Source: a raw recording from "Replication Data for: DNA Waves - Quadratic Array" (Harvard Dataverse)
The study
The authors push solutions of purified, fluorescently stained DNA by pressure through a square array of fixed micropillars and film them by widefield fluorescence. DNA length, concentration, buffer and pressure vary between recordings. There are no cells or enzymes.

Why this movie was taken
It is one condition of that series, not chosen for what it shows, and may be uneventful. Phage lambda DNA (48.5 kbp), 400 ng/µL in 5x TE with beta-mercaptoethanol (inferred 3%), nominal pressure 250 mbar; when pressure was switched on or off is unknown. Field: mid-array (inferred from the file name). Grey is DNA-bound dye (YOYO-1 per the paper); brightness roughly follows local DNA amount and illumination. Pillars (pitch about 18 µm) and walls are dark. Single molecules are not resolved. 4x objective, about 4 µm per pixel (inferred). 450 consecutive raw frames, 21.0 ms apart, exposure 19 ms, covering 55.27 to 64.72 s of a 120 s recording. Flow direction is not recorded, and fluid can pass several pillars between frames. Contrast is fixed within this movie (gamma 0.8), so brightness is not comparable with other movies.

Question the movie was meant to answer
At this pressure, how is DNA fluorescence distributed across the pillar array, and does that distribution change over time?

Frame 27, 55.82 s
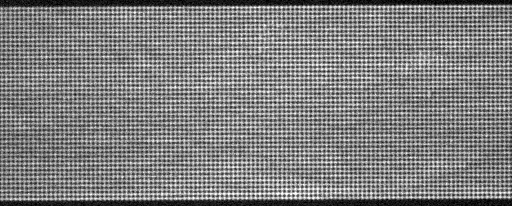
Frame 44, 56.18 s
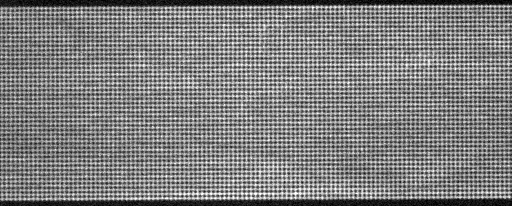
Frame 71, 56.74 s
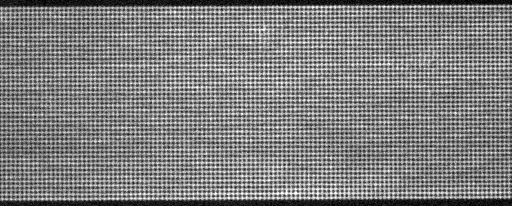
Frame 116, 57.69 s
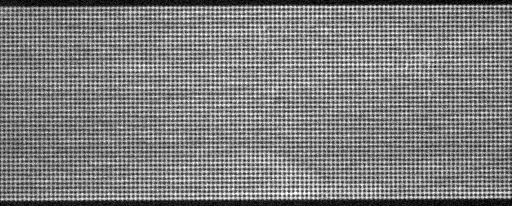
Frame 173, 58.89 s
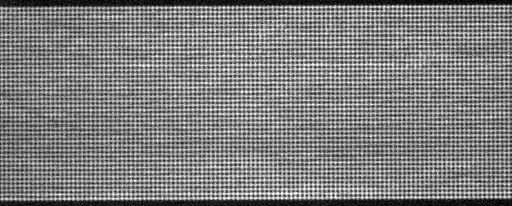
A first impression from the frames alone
One site near the lower wall repeatedly makes slanting DNA-rich and DNA-poor bands. Frames show the slanting rich/poor border returning at about 56.15, 57.7, 59.3 to 59.8, 60.6, 62.1, 63.4, 64.1 and 64.66 s. It keeps one tilt and nearly one place, although the band is sometimes rich and sometimes poor. No comparable border appears at the mirror position by the upper wall. Earlier analysis in the notes found a standing slanted step of about 7% in the time average, absent at 25 mbar. Unrelated uneven fluid arriving from upstream should form borders anywhere. Inference: a fixed disturbance, such as a pillar defect, a stagnant pocket or lodged DNA at the wall, seeds or pins an elastic band that appears only above some flow speed. The cause is not visible.

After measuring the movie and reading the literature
Slanted DNA bands stay at fixed places
In one 9.5-second recording of DNA solution pushed through a regular pillar array at a middle pressure, slanted borders between DNA-rich and DNA-poor fluid held their place at two sites near the lower wall while fluid streamed through, although a later paper says waves in such arrays have no preferred place.

When a solution of long DNA is pushed through pillars fast enough, the stretched molecules store elastic stress and the DNA gathers into rich and poor bands. The first reader saw one place near the lower wall where a slanted border kept returning, and proposed that a fixed disturbance pins it.

What pins it could not be tested: there is no reversed flow, second device, neighbouring pressure or close view, and only 9.45 of 120 s. What follows is one movie of one device.

The border is real. Relative to the 25 mbar movie of the same field, it is a 6.9% standing step, positive in 10 of 10 time blocks. At 1000 mbar the step is -0.9% with a standard error of 1.2%, and the raw step at 25 mbar is 1%. It keeps its sign in 93% of frames and flickers without a dominant period. Strong borders of that tilt are about six times commoner there than a uniform spread predicts, and nearly absent at the mirror position.

It is not the only such site. A larger zone of opposite tilt at lower right also fluctuates strongly in both halves of the movie. Two zones near the upper wall are intermittent, and several other patches do not repeat between halves. The count I keep is two sites, of which only the reader's has a demonstrated standing step.

Fluid fluctuations move left to right while the band stands still. Fluctuation grows 1.8-fold along the approach, matched by 1 of 280 parallel lanes, which overlaps the site. Local amplification therefore explains the location best. Against a clean verdict, tracing upstream does not distinguish the band from ordinary fluid, because both lose correlation within about 100 px.

The border runs to a wall blemish visible at the other two pressures of this field, which suits the reader's idea. But it lies mostly upstream of the blemish, no missing pillar is visible, and fluctuating zones elsewhere are no nearer to fixed bright spots than chance. Wall reflection of oblique waves, or lanes bent by debris, remain possible. An optical cause is excluded: a camera-fixed arc lies nearby, but it cancels in the division and does not vary.

The source paper could not be opened. The nearest paper opened, PMC10893274, says that waves in the quadratic array have no local bias and average to no pattern, while fluctuating regions in a disordered array stay in place. What is left as new is narrow: one excerpt at an intermediate pressure where the regular array does show a local bias. Its permanence and cause are open.

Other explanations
1. Uneven fluid from upstream. For: some patches can be followed for tens to hundreds of px, and tracing is inconclusive. Against: 60 events at A against 10 expected, local growth found in 1 of 280 parallel lanes. It may supply the modulation, not the location. About 10%.
2. Laminar lanes bent by debris or a flawed pillar, without instability. For: fixed bright spots are shared between pressures (606 px overlap, null maximum 139); A's standing step would look like this. Against: absent at 25 mbar, where slow streamlines should bend the same way; extra local fluctuation. About 17%.
3. Interference or wall reflection of oblique elastic waves, no defect. For: borders of opposite tilt meet at the lower wall; a later paper suggests interfering counter-propagating waves for its time averages. Against: no counter-propagating wave was detected here; not tested directly. About 20%, overlapping the main explanation.
4. Chance from a short excerpt. For: three second-half patches were absent in the first half. Against: A and lower right hold in both halves and A in 6 of 6 segments. Below 5% for A.
5. Optics. For: a camera-fixed arc lies beside A. Against: time variation, and absence in two movies of the same field. Below 3%.

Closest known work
PMC10893274 (opened), Geometry-Dependent Elastic Flow Dynamics in Micropillar Arrays; nearest known. Same: lambda DNA waves in a quadratic array; 4x, 30 s time averages (Fig. 6, caption only seen); in its disordered array stable and strongly fluctuating regions last indefinitely and reappear in the same places after the pressure is cycled; its Fig. 1 caption notes fabrication defects. Different: it says the quadratic array shows waves 'without any local bias', so that a sufficiently long average 'will not produce any pattern'. What is left as new: in a regular quadratic array at 250 mbar, one excerpt does show a local bias. Whether its Fig. 6A shows traces of this is unknown.
PMC10603618 (opened), Using symmetry to control viscoelastic waves in pillar arrays: pillar shape sets wave symmetry and onset; the passages read do not mention pinning.
PMC6368571 (not opened; search result), Elastic Alfven waves in elastic turbulence: a lead for rival 3 only.

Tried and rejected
- 'One site only': rejected; two sites hold in both halves, two more are intermittent.
- My earlier count of four fixed zones: narrowed by the half-movie test; of 12 patches found in the two halves, 5 keep at least 1.6x in the other half (A twice, lower right twice, upper left once), 3 fall below 1.
- Regular recurrence: no dominant period (2.43 Hz peak holds 9% of power).
- Sign reversal at A: 7% of frames only; rich-side and poor-side fluctuations correlate +0.45.
- Tracing A upstream: not above nulls, but controls also lose correlation by 100 px; inconclusive.
- Fluctuating zones at fixed bright spots: not supported (rank 0.55).
- Visible defect at A: bright wall gaps near x=295, no clearly missing pillar at 4 um/px.
- Half-movie map correlation 0.88: dominated by horizontal lanes, not used.
- Averaging or excerpting as the source: main frames are consecutive raw frames. The 25 mbar movie averages frame pairs, which lowers its noise and fast fluctuation but not its mean step. The excerpt is 9.45 of 120 s, so permanence is unknown.

